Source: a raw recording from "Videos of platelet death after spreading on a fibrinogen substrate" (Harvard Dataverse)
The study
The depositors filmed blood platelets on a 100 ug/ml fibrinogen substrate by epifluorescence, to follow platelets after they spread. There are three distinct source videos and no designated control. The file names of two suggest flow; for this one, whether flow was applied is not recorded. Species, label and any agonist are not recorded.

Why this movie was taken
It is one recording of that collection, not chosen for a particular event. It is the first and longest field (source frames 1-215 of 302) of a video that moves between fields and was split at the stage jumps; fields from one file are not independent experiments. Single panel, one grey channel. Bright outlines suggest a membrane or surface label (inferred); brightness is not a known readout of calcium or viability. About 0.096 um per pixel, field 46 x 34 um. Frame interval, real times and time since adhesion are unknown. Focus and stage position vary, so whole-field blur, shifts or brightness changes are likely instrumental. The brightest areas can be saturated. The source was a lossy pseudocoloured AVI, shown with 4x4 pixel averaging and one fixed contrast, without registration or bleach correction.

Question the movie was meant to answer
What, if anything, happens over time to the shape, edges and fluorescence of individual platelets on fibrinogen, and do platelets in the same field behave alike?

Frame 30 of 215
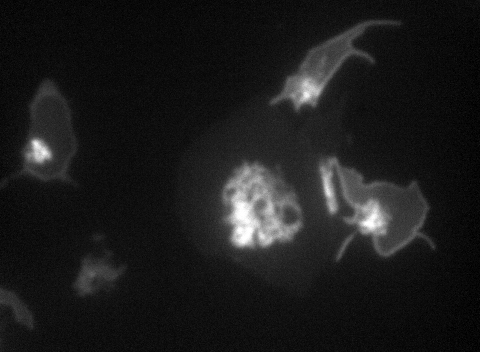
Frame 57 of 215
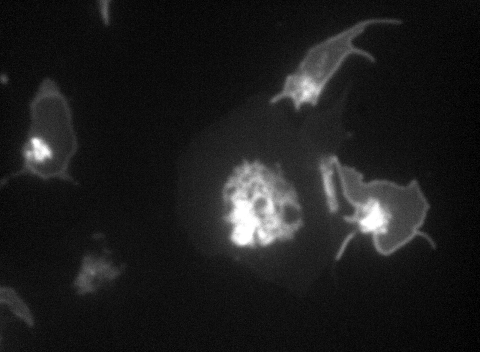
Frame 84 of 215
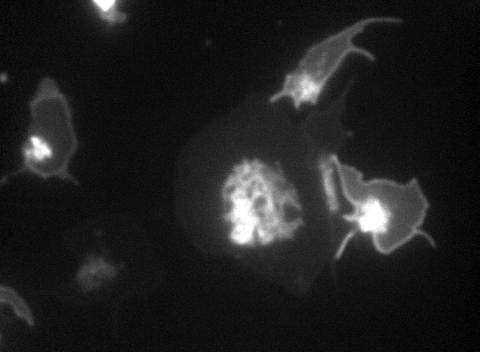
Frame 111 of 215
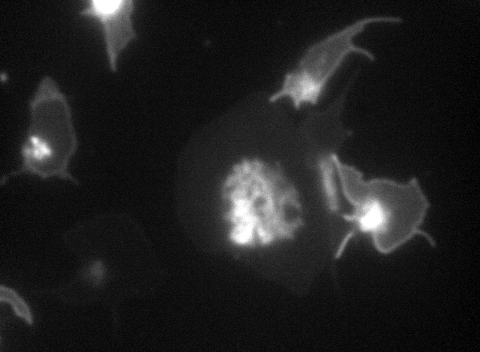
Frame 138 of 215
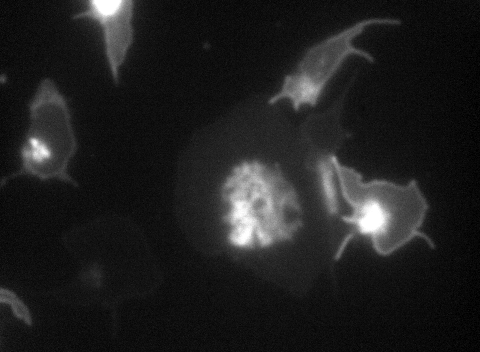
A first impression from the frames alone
Patchy centre disappears within about ten frames and leaves a small spot, while the broad sheet holds. Seen: the patchy centre is stable for about 80 frames. It then fades abruptly, outlying pieces first, leaving a small spot by about frame 92 that later looks ring-like. Neighbours do not fade with it, and earlier measurement found the cell's total signal fell by about two-fifths. The sheet does not retract or balloon. Known: platelets can secrete granules or shed membrane, but central clearing with an unmoved lamella is not the usual procoagulant sequence. Inference: candidates are a secretion-like loss, local membrane or label loss, or detachment of an overlying fragment or second platelet. The abruptness in one cell among stable neighbours makes this the strongest event in the movie.

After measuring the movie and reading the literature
One spread platelet's bright centre suddenly fades
In one of five flattened blood platelets with a bright centre in this movie, about half of the central fluorescence faded where it lay within about five frames, leaving a small spot while the thin outer sheet kept its shape; the cause is untested because the dye is not recorded.

What would decide the mechanism cannot be tested here: the dye, frame interval and platelet viability are unrecorded, and there is no z-stack or granule, calcium or annexin V signal. What follows is one event, in 1 of 5 bright-centred platelets.

A spread platelet is a thin sheet around a thicker centre where granules and internal membranes collect. In the lower-left platelet that patchy centre stays stable for about 80 frames and then loses half its signal, centred on frame 84.7 and taking about five frames. Counting light out to 60 px, 40% is gone. The other four centres change to 0.96-1.19 of their earlier signal over the same frames, and neighbour sharpness is steady. Compression, averaging and focus act on the whole field and would not do this to one cell.

Two details of the first report change. The loss is not strictly from the outside in: points across the centre fade nearly together, with a weak lower-left-first trend explaining 30% of the timing, and an isolated dot is among the last to go. And the sheet did not simply hold. It keeps its shape, but brightens before the loss and is flat during it. A neighbour's sheet gained about 1 unit too, against 1.1-1.7 here, so I do not treat that as a forerunner.

How was the signal lost? The pattern dims where it lies. Simulated peeling, with the lifted part kept in view or removed at a moving edge, matches worse than dimming in place. Against a perfectly uniform fade, the pattern drifts by about 1 px and its correlation falls to 0.83. A faint blob appears 6 um away at frames 85-87 but carries only 2-3% of the missing light. Thin material shed gradually and carried off between frames is not excluded. Upward movement out of focus should have kept the total light, which fell.

My best reading, at about 65%, is loss of label from the platelet's own central compartment, by emptying outward or by the dye no longer being retained. That the patches are granules or internal membrane is inference.

None of five other movies shows a clear single-cell repeat, and three were too short to say much. The nearest event, puncta lost in several platelets together, comes with an optical disturbance.

In print, platelet granules are known to centralise and discharge through the canalicular system (PMC8131365). Procoagulant platelets balloon and shed vesicles (PMC6012506, PMC5459805). What I did not find, in a limited search, is this fast central loss beneath an unmoved sheet.

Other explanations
1. An overlying fragment or second platelet detaches: about 20%. For: weak lower-left-first sweep; a faint blob 65 px (6 um) away at (295,32) only at frames 85-87. Against: simulated peeling with the part kept in view, or removed at a front, does not match; the isolated dot fades too; the blob holds only 575-1,063 units, 2-3% of the loss, and similar transients occur elsewhere in the movie. Not excluded: thin material shed gradually and carried off between frames.

2. Material moves up out of focus: about 6%. For: the remnant looks softer at frames 86-92. Against: widefield total within 60 px should be kept but falls 40%; neighbour focus is constant.

3. Spreading into the sheet: about 2%. Sheet contrast is flat during the loss; one sheet region even falls, 3.63 to 2.72.

4. Stage, focus, splice, exposure, bleaching, or processing: about 3%. The AVI compression, pseudocolour conversion, 4x4 averaging and fixed contrast act on every cell alike and could not halve one unsaturated centre over 5 frames (inference supported by). They could hide a faint halo or a small departing fragment.

5. Local quenching or membrane shedding: not separable from the favoured class; the remaining 4% is other causes.

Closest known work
Nearest opened: PMC8131365 (passages read). Same: in spread platelets activated with PMA, organelles and granules gather centrally and granules fuse with the open canalicular system to release cargo. Differs: the granule time course is from platelets fixed at set times; the passages read show no single live platelet losing its centre in a few frames. Left as new: only the fast in-place time course in one live cell, with a surviving core and an unmoved sheet.

PMC6012506 (passages read): procoagulant ballooning, spreading and microvesiculation on collagen, with the canalicular system as membrane reservoir. Differs: ballooning and break-up, neither seen here.

PMC5459805 (passages read): synchronised ballooning in aggregates on collagen, then a microvesicle surge. Differs: synchronous, ballooning, collagen.

PMC7281675 (abstract only, not opened): live single-platelet adhesion and spreading on fibrinogen, not late central loss.

PMC6048188 (abstract only, not opened): granule disappearance as a readout of degranulation, in mast cells.

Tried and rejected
- Defocus: neighbour sharpness constant, flux not conserved.
- Transfer into the sheet: flat during the loss.
- Sheet brightening as a cell-specific forerunner: withdrawn, because the big neighbour's sheet gains about 1 unit over the same frames.
- My left-cell sheet control region included the bright centre and is not used.
- First simulated sweep used a wrong threshold over the whole image and is not used; redone in a check.
- Departing bright fragment: only a 2-3% blob. The transient census was noisy, with many false events at frames 122-124 and 133-136, and gives no chance rate.
- First satellite box was misplaced, replaced in a check.
- scippingflow_field1 as a repeat: rejected as field-synchronous.
- One literature search was refused at the limit.

